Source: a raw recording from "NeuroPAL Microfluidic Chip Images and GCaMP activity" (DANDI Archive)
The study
The authors record activity across the head neurons of young adult C. elegans to ask how identified neurons represent chemical stimuli. The NeuroPAL strain (OH16230) carries a colour code that lets each neuron be identified in a separate still image; those colours are not shown here.

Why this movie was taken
It is one of many similar recordings of different worms, made with the same three stimuli in varying order. The worm is semi-immobilized in a microfluidic chip. GCaMP6s is in the nuclei of all neurons: each round spot is a nucleus, brighter when calcium rises. Fine specks behind the brain are probably autofluorescent gut granules. Pulses of 10 s: 2-butanone (odour) 19.8-29.8 s, 160 mM NaCl (salt) 79.8-89.8 s, 2,3-pentanedione (odour) 139.8-149.8 s. Spinning-disk confocal, 4 volumes a second; each frame averages 3 volumes, about 0.75 s apart, so faster changes are blurred. The clip is an excerpt, 0 to 179.2 s. One grey panel: maximum projection of 21 planes 1.5 µm apart, so nuclei at different depths can overlap. Pixels 0.267 µm. Contrast is fixed (gamma 0.7); motion and bleaching are uncorrected. The view may be rotated or mirrored; no neuron is labelled.

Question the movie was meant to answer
Does the calcium signal of any head neurons change around each chemical pulse, and if so which nuclei, when and in which direction?

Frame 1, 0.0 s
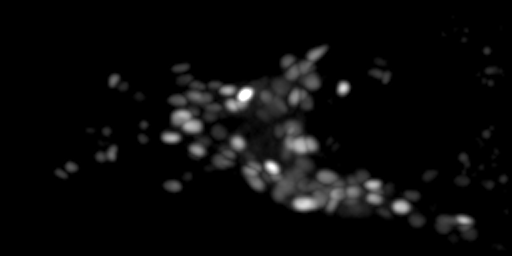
The brain of this young adult worm is a set of head ganglia around the pharynx, seen here through GCaMP6s in its neuronal nuclei. The gut granules place the tail beyond the right edge, so the nose points left. The forward cluster is probably the anterior ganglion, and the dim gap behind it probably holds the nerve ring, a neuropil of processes with few nuclei. Behind and below it lie the lateral and ventral ganglia, and a tapering chain of nuclei probably leads into the retrovesicular ganglion and ventral cord.

In other work, amphid sensory neurons, with cell bodies mostly in the lateral ganglia, send dendrites to the nose and axons into the ring, where interneurons turn their signals into motor commands. AWC is held down by attractive odours such as butanone and pentanedione and fires when they are removed, AWA detects several odours directly, and the ASE pair reports salt steps up or down. Responses may therefore come at onset or at removal.

No stimulus has been given yet, so this is baseline. Nuclei already differ widely: one beside the ring gap saturates, a few ventral ones are bright, and many are dim. A single frame cannot separate ongoing activity from unequal sensor expression, and overlapping depths can add brightness.

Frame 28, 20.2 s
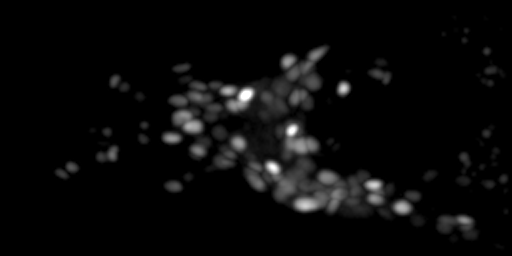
The brain is active before any odour arrives. One compact nucleus just behind the ring gap, probably in the lateral ganglion, is dim until about 10 s, distinctly brighter by 13.5 s and among the brightest by 20.2 s. Its calcium began to rise some 9 s before butanone, so the odour cannot have started this response; spontaneous firing or network drive is more likely. A rear ventral nucleus roughly doubles with it from about 15 s, and a small nucleus far back on the dorsal side joins them, while a nucleus just in front of the rear ventral one loses about half its calcium between 9 and 12 s. Neighbouring nuclei hold their positions, which argues against motion.

A nucleus at the dorsal edge of the ganglia rises to about 5 s, falls, then rises again from about 15 s, and one on the ventral side of the ring gap does the reverse. In other worms, opposed pairs like these include backward and forward command cells and, switching faster, dorsal and ventral head-bending motor neurons (PMC13661047); which applies here is a guess.

Butanone began only about 0.4 s ago, so this frame cannot yet show a clear odour response.

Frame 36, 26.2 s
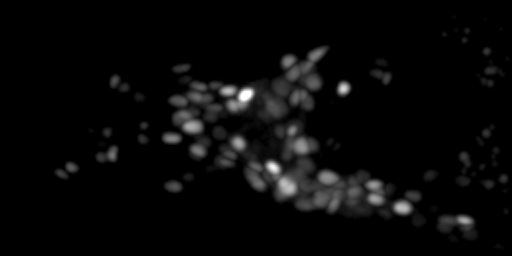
The brain now shows its first changes timed to butanone, in both directions. At the front of the ventral group, one nucleus, or two overlapping, brightens by 21.0 s, is strong by 22.5 s and stays high through 26.2 s. Its calcium thus starts to rise within about 1.5 s of odour onset and holds, as expected of an odour-activated sensory neuron such as AWA or a neuron it drives; its identity is a guess. A nucleus on the dorsal side of the ring gap rises more weakly from about 21.7 s, possibly a bilateral partner.

A bright nucleus on the ventral edge starts to dim by 21.0 s and has lost about two thirds of its signal by 24 s. A nucleus just behind the lateral one, already drifting down, loses about half, and a ventral neighbour about 40%. Odour suppression, as in AWC, would fit the first, but a loss shared by several cells could also be circuit inhibition. The dorsal-edge nucleus stays high until about 24 s, so the ventral-edge fall is not part of its cycle.

The lateral nucleus that rose before the pulse fades later, mainly between 22.5 and 26.2 s, and the rear ventral one fades too, perhaps because their shared episode ended. Other neighbours hold steady, so neither motion nor bleaching explains these changes. One pulse cannot prove causation.

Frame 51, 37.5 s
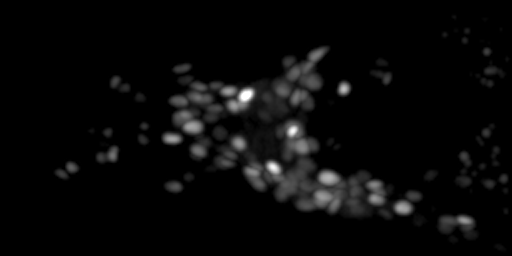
The brain now responds to the removal of butanone, and the removal sorts its neurons. The ventral nucleus that rose with the odour stays bright to 28.5 s, weakens by 31.5 s and has lost its glow by 33.7 s; its weaker dorsal counterpart fades alongside it. Tracking both edges of the pulse strengthens the odour-activated reading for both, and the bilateral pairing, though one pulse still proves neither.

A nucleus farther back in the ventral group does the opposite: it creeps up slightly during the last seconds of odour, about doubles between 29.2 and 31.5 s, then decays through 37.5 s. A sharp OFF transient like this fits AWC, released from odour inhibition, but the identity is a guess. A ventral neighbour and a nucleus on the dorsal side behind the ring gap brighten late and modestly, by 36 to 37.5 s, and a broad, fainter nucleus behind the ring gap by 31.5 s.

Overlapping that one, the compact lateral nucleus bottoms out until about 31.5 s, then climbs to 37.5 s as its opposite in the ventral group falls. This delay suggests downstream network drive or another spontaneous event. The dorsal-edge nucleus dims while its partner on the ventral side of the ring gap rises, both starting before removal, so this second exchange is probably internally timed.

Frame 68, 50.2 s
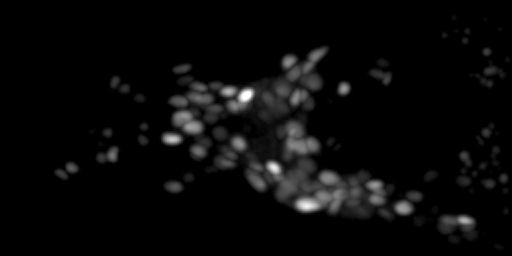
The odour is long gone, yet the brain keeps changing, so this interval mostly shows slow aftereffects or ongoing network activity. The ventral-edge nucleus that dimmed during butanone begins to rise at about 37 to 39 s, is halfway by about 44 s and is one of the brightest by 50.2 s. A ramp starting some 8 s after removal is slower than the sharp OFF transient seen earlier, which weakens the AWC-like reading of this cell; an interneuron or motor neuron changing state is more likely.

The OFF nucleus continues to decay, mostly by 42 s, as expected of a transient response. Meanwhile the dorsal-edge nucleus brightens from about 38 s and stays up, while its partner on the ventral side of the ring gap falls to about a third. This is the return half of their exchange, and could mark a switch in motor command or in head-bending drive, though no behaviour is visible. A nucleus at the front of the anterior ganglion also gains calcium, to about 45 s.

The compact lateral nucleus stays high to about 47 s, then drops between 48.0 and 50.2 s. With no stimulus near, this second episode supports self-generated activity.

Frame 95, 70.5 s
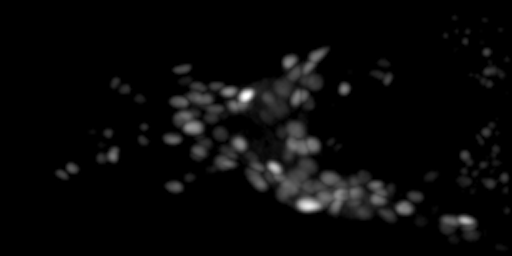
No stimulus is present, 20 s or more after butanone and still before salt, so these changes probably reflect the brain's own network activity. The dorsal-edge nucleus dims by 54 to 57 s, stays low to 63.7 s and is bright again by 67.5 s. While it is low, two nuclei along the ventral side of the ring gap brighten by 57.0 s, then fade, mostly by 67.5 s; the stronger is the same partner as before. This is the third such exchange, after those at about 9 to 16 s and 27 to 39 s, so the reciprocity is consistent with or without odour. Forward and backward command cells, or dorsal and ventral head-bending motor neurons, alternate this way in other worms (PMC13661047); the choice is a guess.

A nucleus at the front of the anterior ganglion loses calcium much more slowly, from very bright to moderate by 70.5 s. A neighbour just behind it barely changes, so general bleaching is an unlikely cause. The ventral-edge nucleus holds its high level throughout, unmoved by the exchange, which suits a persistent state better than a sensory transient. The compact lateral nucleus stays low, while the ventral nucleus that opposes it rises from about 50 s and stays up, a second reciprocal pair.

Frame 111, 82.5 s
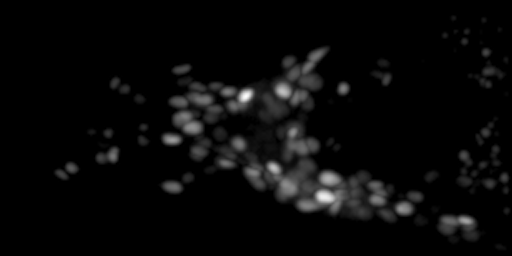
The brain is quiet until salt arrives, then several neurons change together. From 70.5 to 79.5 s most nuclei are steady, apart from a slow rise at the front of the anterior ganglion. By 82.5 s, within 2.7 s of salt onset, two nuclei in the middle of the ventral group and one on the dorsal side behind the ring gap have brightened strongly. The upper of the ventral two lies where the sharp OFF response to butanone occurred, so one cell probably answers both. Smaller rises appear at the front of the ventral group, where the odour-activated nucleus lies, and in the compact lateral nucleus.

In other work ASEL responds to salt increases and can recruit AWC^ON (PMC4577979), while ASH in naive worms responds strongly only at higher salt (PMC8429449). An AWC-like cell would fit the upper nucleus; so many risers suggest interneurons are already engaged.

The ventral-edge nucleus, high since about 50 s, loses about half its signal between 80.2 and 82.5 s, and the nucleus behind the lateral one dims with it, as both did at butanone onset. The dorsal-edge nucleus also dims and its ring-gap partner rises, but both start about 1 s earlier, at onset or just before. Their own cycle may simply have turned here. Neighbours hold position, so motion is an unlikely cause.

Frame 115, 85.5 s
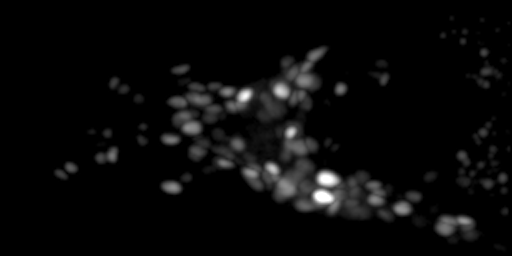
The brain sustains its salt response 3 to 6 s into the pulse, and it now extends to neurons that lagged at onset. The two mid-ventral nuclei keep gaining calcium: the more ventral reaches display saturation by 83.2 s and its neighbour about 1.5 s later, so their peaks are hidden. A sustained rise while salt is present would fit salt-activated sensory neurons or interneurons they drive. ASH is possible, but since the upper one probably also fired when butanone left, the two need not be a bilateral pair.

At the front, an isolated anteroventral nucleus about doubles. Several others lose calcium instead: two nuclei at the front of the anterior ganglion and a slim one on the dorsal side behind the ring gap fall by roughly 40%, so salt, or the network state it triggers, silences some neurons as it drives others.

The compact lateral nucleus climbs steadily through 85.5 s, a slower course that suggests downstream drive, although its earlier spontaneous episodes keep chance timing possible. A broad nucleus just behind the bright dorsal one also brightens, while the ventral-edge nucleus dims further. The bright dorsal nucleus largely holds its early rise.

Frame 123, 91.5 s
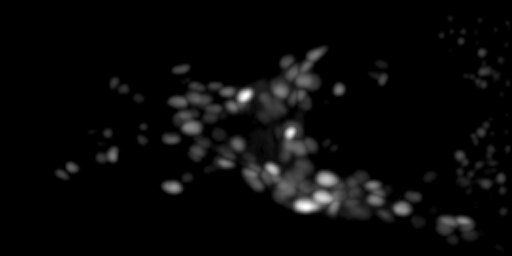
The brain now responds to salt removal, with opposite changes in adjacent ventral neurons. The two mid-ventral nuclei stay saturated through 89.2 s, then both lose calcium by 90.7 s and more by 91.5 s. Because they track both edges of the pulse together, the salt-activated reading is stronger. The front ventral nucleus that followed butanone also loses its smaller salt rise, so it is not strictly odour-specific.

Just in front of the mid-ventral two, the ventral-edge nucleus stays dim to 89.2 s, is bright by 90.7 s and saturates at 91.5 s. A rise within about 1 s of removal suggests an OFF sensory neuron. In other work ASER loses calcium at a salt upstep and shows a large, long-lasting rise at a downstep, and its partner AIB follows it (PMC6333676); either would suit this cell, though its slow rise after butanone fits less well.

The dorsal nucleus behind the ring gap declines from about 87.7 s, while salt is still present, suggesting adaptation or fading drive. The dorsal-edge nucleus starts to recover at about 90.7 s and its ring-gap partner to fall, so their cycle turns with removal, by response or coincidence. The anterior front nuclei stay dim. The compact lateral nucleus stays high after removal, so it does not simply follow salt.

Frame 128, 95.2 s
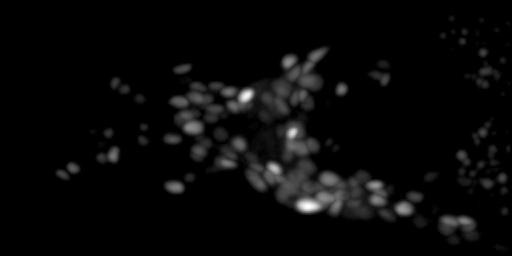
The brain is now shutting down its salt response while the salt-removal response persists. Both mid-ventral nuclei lose calcium smoothly through 95.2 s, the more ventral one almost to the level of its neighbours. This gradual fall probably reflects calcium clearance and slow GCaMP6s decay after the drive ends, so it need not mean continued firing. The dorsal nucleus behind the ring gap also completes its earlier decline.

The ventral-edge nucleus stays saturated more than 5 s after removal. A falling-salt sensor could hold calcium this long, but saturation hides whether it is still rising or already decaying. The dorsal-edge nucleus doubles its calcium between 91.5 and 94.5 s as its partner on the ventral side of the ring gap fades by about half. This continues the turn that began with removal, so salt offset may have triggered it, but an exchange lasting about 11 s also occurred with no stimulus, near 54 to 66 s, and coincidence is possible.

The two anterior front nuclei and the slim dorsal nucleus that dimmed during salt have not recovered, so that loss outlasts the stimulus. The compact lateral nucleus declines only slightly, consistent with indirect drive or another spontaneous episode.

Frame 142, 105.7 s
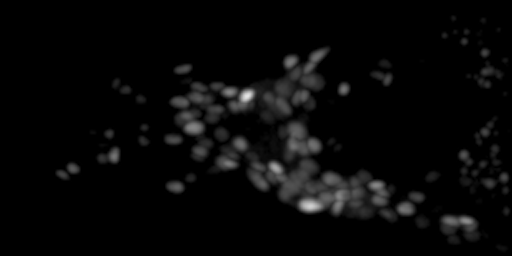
The brain is returning toward baseline 5 to 16 s after salt removal, and its neurons switch off with different kinetics. The ventral-edge OFF nucleus comes off display saturation by about 97 s and declines gradually, still among the brightest at 105.7 s. Its calcium rose within about 1 s of removal, so this slow decay fits a falling-salt response that adapts, as ASER might, better than a motor state that ends abruptly; the identity remains a guess.

The compact lateral nucleus behaves differently. It dims only slowly to 102.0 s, then loses most of its remaining signal by 104.2 s, exposing the broad, dim nucleus overlapping it. Its earlier odour-free episode also ended in a quick drop, which supports self-sustained or network-driven activity that salt may have prolonged or triggered.

The nucleus just behind it and one in the mid-ventral group brighten modestly from about 96 to 98 s. Both had dimmed during salt, so this is probably delayed recovery, and it begins before the lateral drop. The anterior front nuclei remain dim. The mid-ventral salt-activated pair shows only residual decay.

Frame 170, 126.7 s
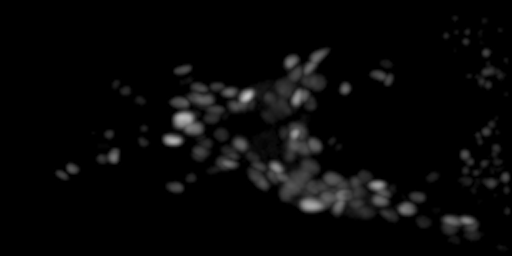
With no stimulus present, the brain generates its own coordinated activity more than 20 s after salt. Two nuclei at the front of the anterior ganglion stay low, as they have since salt, until about 113 s, rise together by 116.2 s and stay high through 126.7 s, while the nucleus between them stays steady. A slim nucleus on the dorsal side behind the ring gap, also silenced during salt, rises at the same moment. Their shared fall and recovery, some 30 s apart, suggest a common input or electrical coupling. One is the front nucleus that lost calcium slowly before salt, so its episodes can also occur without a stimulus.

The dorsal-edge nucleus dims by 112.5 s, stays low at 116.2 s and recovers by about 121 s, while its partner on the ventral side of the ring gap brightens, then fades. This is the fifth exchange of the recording, about 28 s after the one that began at salt onset, so it looks more like a recurring motor rhythm than a stimulus response, though no behaviour is visible.

The compact lateral nucleus rises again between 123.0 and 126.7 s, just after its opposite in the ventral group falls, and a rear ventral nucleus starts to rise too. This is over 13 s before pentanedione, so a high level at that pulse would need cautious reading. The ventral-edge OFF nucleus keeps declining slowly.

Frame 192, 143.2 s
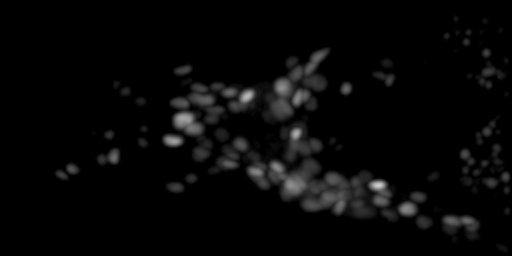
Pentanedione, on for 3.4 s by 143.2 s, now drives several neurons in both directions. Between 140.2 and 143.2 s, a nucleus at the front of the ventral group, or two overlapping, brightens with two on the dorsal side of the ring gap. The ventral one and the lower dorsal spot, itself probably two nuclei, lie where butanone responses appeared, so a general odour sensor such as AWA gains support there, though identity remains a guess. The upper dorsal one stayed flat through butanone and matches the nucleus driven by salt, so it probably combines different inputs.

The ventral-edge nucleus, still fairly bright before the odour, loses more than half its signal from about 141 s, a third onset fall. That weakens my ASER reading; odour-inhibited AWC or a cell inhibited by several sensors would fit better. The dorsal-edge nucleus dims and its ring-gap partner rises from about 137 s, before the odour, so pentanedione started neither and the ventral-edge fall is separate from their cycle.

The compact lateral nucleus is highest around 131 to 133 s, and a rear ventral one rises from about 125 s and peaks near onset, with a small dorsal nucleus far behind. All were active before pentanedione, as a similar group was before butanone.

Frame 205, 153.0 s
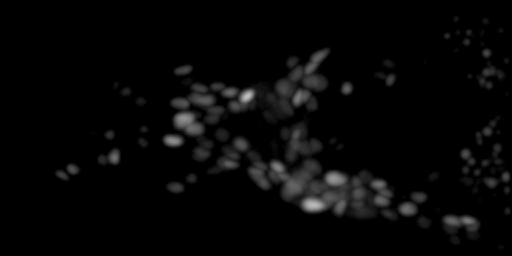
The brain now responds to the removal of pentanedione. The ventral-edge nucleus, low since the odour arrived, is still dim at 150.0 s, bright by 151.5 s and brighter at 153.0 s. A rise within 2 s fits AWC released from odour inhibition. In other work, ablation shows that one AWC cell is needed for attraction to butanone and the other to pentanedione, although both respond to each (PMC12324235). Its slow rise after butanone would suit the pentanedione-sensing cell, though its rapid response to salt removal keeps ASER possible.

A second nucleus above and behind it brightens slightly by 148.5 s, then about doubles by 151.5 s. It lies where the butanone OFF transient occurred and where the upper salt-activated nucleus lies, and before butanone's removal it crept up too. Stronger after butanone than pentanedione, it would suit the butanone-sensing AWC; overlapping cells remain possible.

The odour-activated front ventral nucleus holds to 150.0 s, then fades, again tracking both edges. The dorsal two weaken too, partly by 148.5 s, suggesting adaptation. The compact lateral nucleus collapses between 150.0 and 153.0 s as its opposite in the ventral group begins to rise; removal may have ended that episode, but earlier ones ended without it. The rear ventral nucleus dims while odour is still present.

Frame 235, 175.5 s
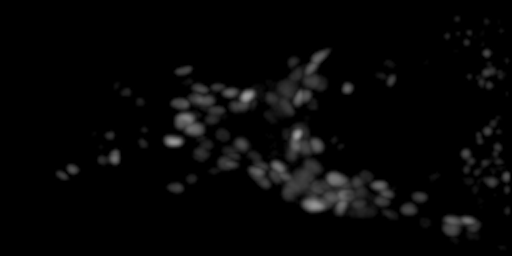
The brain passes from its pentanedione-removal response back into self-generated activity. The ventral-edge OFF nucleus fades gradually to 175.5 s, as expected of calcium clearance and adaptation, and the odour-activated front ventral nucleus finishes its faster decline. The OFF nucleus above and behind the ventral-edge one dips by 155 s, rises again near 158 s with a small flare in a ventral neighbour, then fades, so its response is not one simple decay.

The dorsal-edge nucleus recovers from about 152 s, is well up by 156.7 s, then dims between 168.0 and 175.5 s. As it dims, its partner on the ventral side of the ring gap rises. The compact lateral nucleus also rises from 171.7 s and is strong by 175.5 s, joined by the nucleus behind it and, weakly, one in the rear ventral chain, after its opposite in the ventral group falls at about 170 s. With removal over 20 s past, this seventh dorsal-edge exchange favours internal generation, probably of motor commands or head bending.

The ventral-edge nucleus shows no matching drop, so its stimulus-locked falls look separate from this shared rhythm. AWC remains a plausible guess, with ASER or an inhibited interneuron not excluded.

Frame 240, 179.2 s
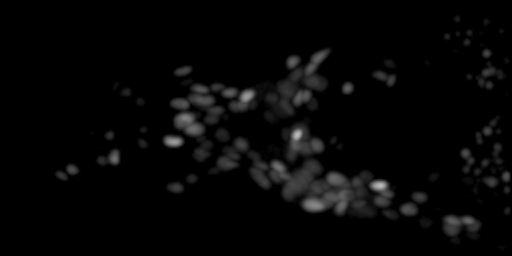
The brain ends the clip in another self-generated switch, almost 30 s after pentanedione left. The dorsal-edge nucleus, low at 175.5 s, regains calcium from about 177 s, while its partner on the ventral side of the ring gap fades. This completes the same opposed exchange seen throughout the recording, with and without a stimulus, so internal generation, perhaps alternating motor commands or head-bending drive, remains the best guess.

The compact lateral nucleus keeps climbing, and a rear ventral nucleus more than doubles from 175.5 s to become one of the brightest. A small nucleus far back on the dorsal side rises with it. The same three were active together before butanone and again before pentanedione, so they probably share a network input. Since they keep rising as the dorsal-edge nucleus recovers, a single two-state switch is too simple; at least two overlapping rhythms, or a sequence, would fit better.

The nucleus above and behind the ventral-edge OFF cell continues to fade, whereas the OFF cell itself barely changes, again standing apart from this network activity.

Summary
The worm's head ganglia combine stimulus-locked sensory signals with ongoing network activity, both read here as GCaMP6s calcium in neuronal nuclei. A front ventral nucleus (or two overlapping) and a weaker dorsal spot rose during butanone (19.8-29.8 s) and pentanedione (139.8-149.8 s) and fell after removal, as an AWA-like odour sensor might; the ventral one also rose weakly to salt. Salt (79.8-89.8 s) strongly drove two mid-ventral nuclei, a dorsal nucleus that also answered pentanedione, and an anteroventral one. The upper mid-ventral nucleus also fired after butanone left (peak near 31.5 s) and, less, after pentanedione left, which suits an AWC cell recruited to salt better than ASH. A ventral-edge nucleus lost half or more of its calcium at all three onsets. It recovered by 90.7 s after salt and 151.5 s after pentanedione, but only ramped up from about 37 s after butanone. Identities are guesses.

Two reciprocal pairs ran throughout. The dorsal-edge nucleus alternated with one ventral of the ring gap seven times, and the compact lateral nucleus alternated with a nucleus in the rear half of the ventral group. Typical nuclei ended the clip about a third dimmer, probably partly from bleaching.

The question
Yes, calcium changes around every pulse, but the movie answers only partly. Rises at onset appear in the front ventral and lower dorsal nuclei for both odours (from 21.0 and 141.7 s), and in the mid-ventral two and upper dorsal nucleus for salt (from about 81.7 s). The upper dorsal nucleus rises again with pentanedione. The ventral-edge nucleus falls at all three onsets (from 21, 81 and 141 s), and one behind the lateral nucleus falls with it. Two anterior nuclei and a dorsal one fall during salt and return only near 113 to 116 s. Rises after removal appear in the upper mid-ventral nucleus for both odours (31.5, 151.5 s) and the ventral-edge nucleus for salt and pentanedione (90.7, 151.5 s). Direction and timing are clear for these cells. Identities are not, each chemical came once, saturation hides peaks, and spontaneous activity could mimic weaker responses. The dorsal-edge change at pentanedione began about 2 to 3 s before the odour, so it is not a response to it.

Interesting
First, the ventral-edge nucleus falls at the onset of two odours and salt, yet recovers quickly only after salt and pentanedione. It could be one sensor inhibited by several chemicals, or a cell such as an interneuron receiving inhibition from others. I am fairly sure of the pattern and unsure of the cause. NeuroPAL identification, repeated shuffled pulses with a buffer control, and recording in *unc-13* mutants, which lack most synaptic release, would test this.

Second, one mid-ventral spot answers salt onset and the removal of both odours. It may be AWC^ON, which ASEL can recruit to salt (PMC4577979), or two cells stacked in depth. Confidence in the pattern is high, in a single cell moderate. The unprojected planes would settle the overlap, and salt pulses in worms whose ASEL cannot signal would test the recruitment.

Third, two reciprocal rhythms overlap. The dorsal-edge pair exchanges about every 28 s after the first cycle, including near 54-66, 109-120 and 168-179 s without a stimulus. The compact lateral nucleus has five episodes (the last still under way at the end), with its opposite falling first on most rises. Confidence in the opposition is high, in its meaning low: backward versus forward command, and dorsal versus ventral head bending, behave this way in other worms (PMC13661047). Identifying the cells and imaging them in moving worms would test it.

